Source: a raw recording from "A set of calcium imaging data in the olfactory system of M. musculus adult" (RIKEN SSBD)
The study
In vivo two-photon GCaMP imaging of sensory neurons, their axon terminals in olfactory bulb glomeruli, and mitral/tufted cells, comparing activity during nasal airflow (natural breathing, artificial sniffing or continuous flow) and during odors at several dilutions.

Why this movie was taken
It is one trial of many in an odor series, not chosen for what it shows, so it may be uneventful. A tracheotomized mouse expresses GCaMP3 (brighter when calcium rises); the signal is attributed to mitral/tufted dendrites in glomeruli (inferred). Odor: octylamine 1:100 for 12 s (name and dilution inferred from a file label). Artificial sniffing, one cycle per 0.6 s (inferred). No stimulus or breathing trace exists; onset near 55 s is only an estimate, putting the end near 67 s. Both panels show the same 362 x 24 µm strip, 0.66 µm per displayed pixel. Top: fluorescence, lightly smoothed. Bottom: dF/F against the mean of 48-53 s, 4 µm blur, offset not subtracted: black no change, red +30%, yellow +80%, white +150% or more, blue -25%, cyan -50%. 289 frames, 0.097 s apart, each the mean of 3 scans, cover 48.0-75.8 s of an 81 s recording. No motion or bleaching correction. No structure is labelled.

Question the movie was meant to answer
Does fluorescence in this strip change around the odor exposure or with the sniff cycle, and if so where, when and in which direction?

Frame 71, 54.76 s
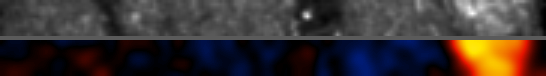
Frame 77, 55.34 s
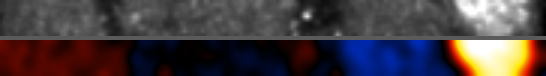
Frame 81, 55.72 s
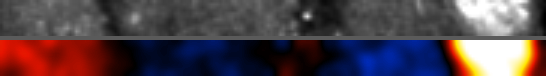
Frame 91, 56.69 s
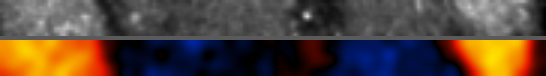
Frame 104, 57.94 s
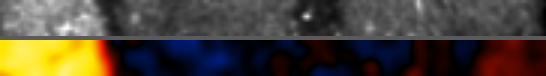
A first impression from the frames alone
One glomerulus reverses sign: sniff-following, then suppressed, then persistently driven. Seen: the tuft pulses about every 0.6 s before odor, sinks to about -14% from 55 s, returns from 58.14 s, and then peaks near 50-60% with each sniff inside unchanged borders. The notes report the same sequence in three repeat octylamine trials. Inference: early lateral inhibition or reduced sensory input is later overtaken by slower excitation. The return comes while the slow glomerulus is at its maximum, so inhibition that follows total bulb activity does not explain it. A glomerulus classed only as inhibited or only as excited would be misread here.

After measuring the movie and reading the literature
One glomerulus falls silent, then becomes strongly driven
In a mouse olfactory bulb, one odor-processing unit that normally pulses with each sniff went quiet for about three seconds when an amine odor arrived, just while its neighbor was strongly active, and then switched to a strong response that outlasted the odor's estimated end, in all four trials available of this one field.

What cannot be tested comes first: there is no blank trial, no other dilution, and no view of the sensory axons, so the cause of what follows is open.

The strip crosses several glomeruli, the neuropil balls where mitral and tufted cells sample one receptor type. One of them, right of the central dark gap, pulses at the artificial sniff rate before odor. When octylamine arrives, the glomerulus at the far right flares and the pulsing one goes quiet: its mean falls 16-17% on my gray-panel scale, about three times below the lowest comparable baseline window, and the 0.6-s rhythm shrinks to about a quarter. About three seconds later it turns, climbs far above rest, regains its rhythm at larger amplitude, and is still bright when the film ends, about 9 s after the inferred odor end. The same sequence appears in 4 of 4 trials, all from this one glomerulus.

Processing is unlikely to have made it. The colour panel's baseline and the gray panel's black point change the size (decoded from the colours: -11%, then +48%) but not the sign or order. Averaging three scans cannot create a 3-s dip. Texture stays registered within 0.15 pixel at the fall and 0.45 pixel later, and neighboring structures change in opposite directions. The excerpt ends before recovery, so how long it persists is unknown.

The first reader argued that the return rules out inhibition following total activity, because the slow glomerulus is then maximal. That excludes inhibition tracking the slow glomerulus alone. The fast neighbor has by then sunk to 4-8% of its peak, and the target recrosses zero within 0.2 s of its fall below 20% in all four trials. Against the neighbor as cause: in trial 20 the target dips 0.29 s before it; half-recovery precedes its return in all four; and the dip varies twofold while the neighbor's signal does not, though that signal is clipped. A shared odor clock explains the timing as well. The long overshoot needs its own excitation in any case.

For the fall, bulb inhibition and loss of sensory drive remain even. Published M/T suppression survives GABA-B block, and earlier glomeruli suppress later ones within a sniff. Yet paired imaging found suppressed calcium nearly always accompanied by suppressed glutamate, and the same paper, the nearest I opened, reports slow recruitment of weak glomeruli at high concentration.

The source paper, probably Iwata et al. 2017, could not be opened and may plot this glomerulus. What remains as new is small: the clean sequence in time, rhythm lost and regained, repeated in one glomerulus.

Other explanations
1. Reduced sensory input (odor inhibits this glomerulus's airflow-driven sensory neurons, then activates them). For: PMC8059884 found suppressed M/T calcium nearly always accompanied by suppressed glutamate. Against: PMC8578712 attributes M/T suppression that survives GABA-B block to feedforward inhibition. About 45%; not separable here.
2. Pure disinhibition when the fast responder stops. For: recrossing within 0.2 s of its return. Against: excitation far above rest for over 15 s, growing after that responder is flat. About 5% as the sole cause of the rise.
3. Inhibition that follows total activity. The target turns positive with the slow glomerulus at 98-99% of peak, which argues against inhibition from that one. The strip holds only a few glomeruli and the fast one has ended, so a total-activity account is weakened, not excluded.
4. Slow odor build-up or sticky amine. Probably contributes to the late rise and persistence; not measured. Small bumps near 67 s in the slow and central glomeruli fit a valve change, inferred.
5. Motion, focus, detector undershoot, bleaching: about 3%. Sub-micron shifts; unequal and opposite changes across the strip.
6. Residual odor from previous trials could feed the baseline pulses. Not excluded without blanks; it would change what is suppressed, not the sequence.

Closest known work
Nearest opened: PMC8059884 (passages read). Same: multi-sniff dynamics at M/T glomeruli, 7.2% purely suppressed and 3.5% biphasic glomerulus-odor pairs; higher concentration makes strong glomeruli adapt and recruits slowly rising responses in weak ones. Differs: glutamate sensor, short odors. Left as new: within one exposure, sniff rhythm lost for about 3 s, then regained larger on a persistent rise, repeated in 4 trials; not seen in the passages I read, which were not the whole paper.
PMC11908152 (passages read): M/T glomeruli switch from suppressed to excited, explained with a model of intra- and interglomerular inhibition; across concentrations, not in time.
PMC12236928 (passages read): M/T cells of later-activated glomeruli suppressed by earlier ones; within a sniff, about 30 to over 180 ms.
PMC8578712 (passages read): M/T suppression persists under GABA-B block; APV+NBQX removes it, leaving a slow tonic rise; pharmacology.
Inagaki et al. 2020 (odor inhibition of sensory neurons in vivo): citation only, not opened. PMC4585128 (habituation reflects reduced peripheral input): abstract only.

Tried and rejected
Sniff phase before versus late: frequency uncertainty (1.62-1.68 Hz) over 20 s and no breathing trace, so no phase shift claimed.
Neighbor as cause, from trial jitter: onsets of fast, slow and target covary (r 0.82-0.99), n=4, no discrimination. Dose test: dip varies twofold at equal (clipped) neighbor signal. Order test: trial 20 dips first; a smoothed -0.08 threshold also gives -0.39 s for trial 20 and 0.00 to +0.48 s for the others.
Slight decline before onset in the main movie (-4.5% at 53-54.5 s): small beside the fall, not explained.
Detector undershoot or general dimming: changes unequal and opposite in sign.
Same cells in both phases: suppression and late-rise maps correlate only -0.29 to -0.70 inside the target, so different M/T cells of the glomerulus may carry each phase.
Gap structure as control: pulses and rises late like the target but shows no early fall; dim, unidentified.

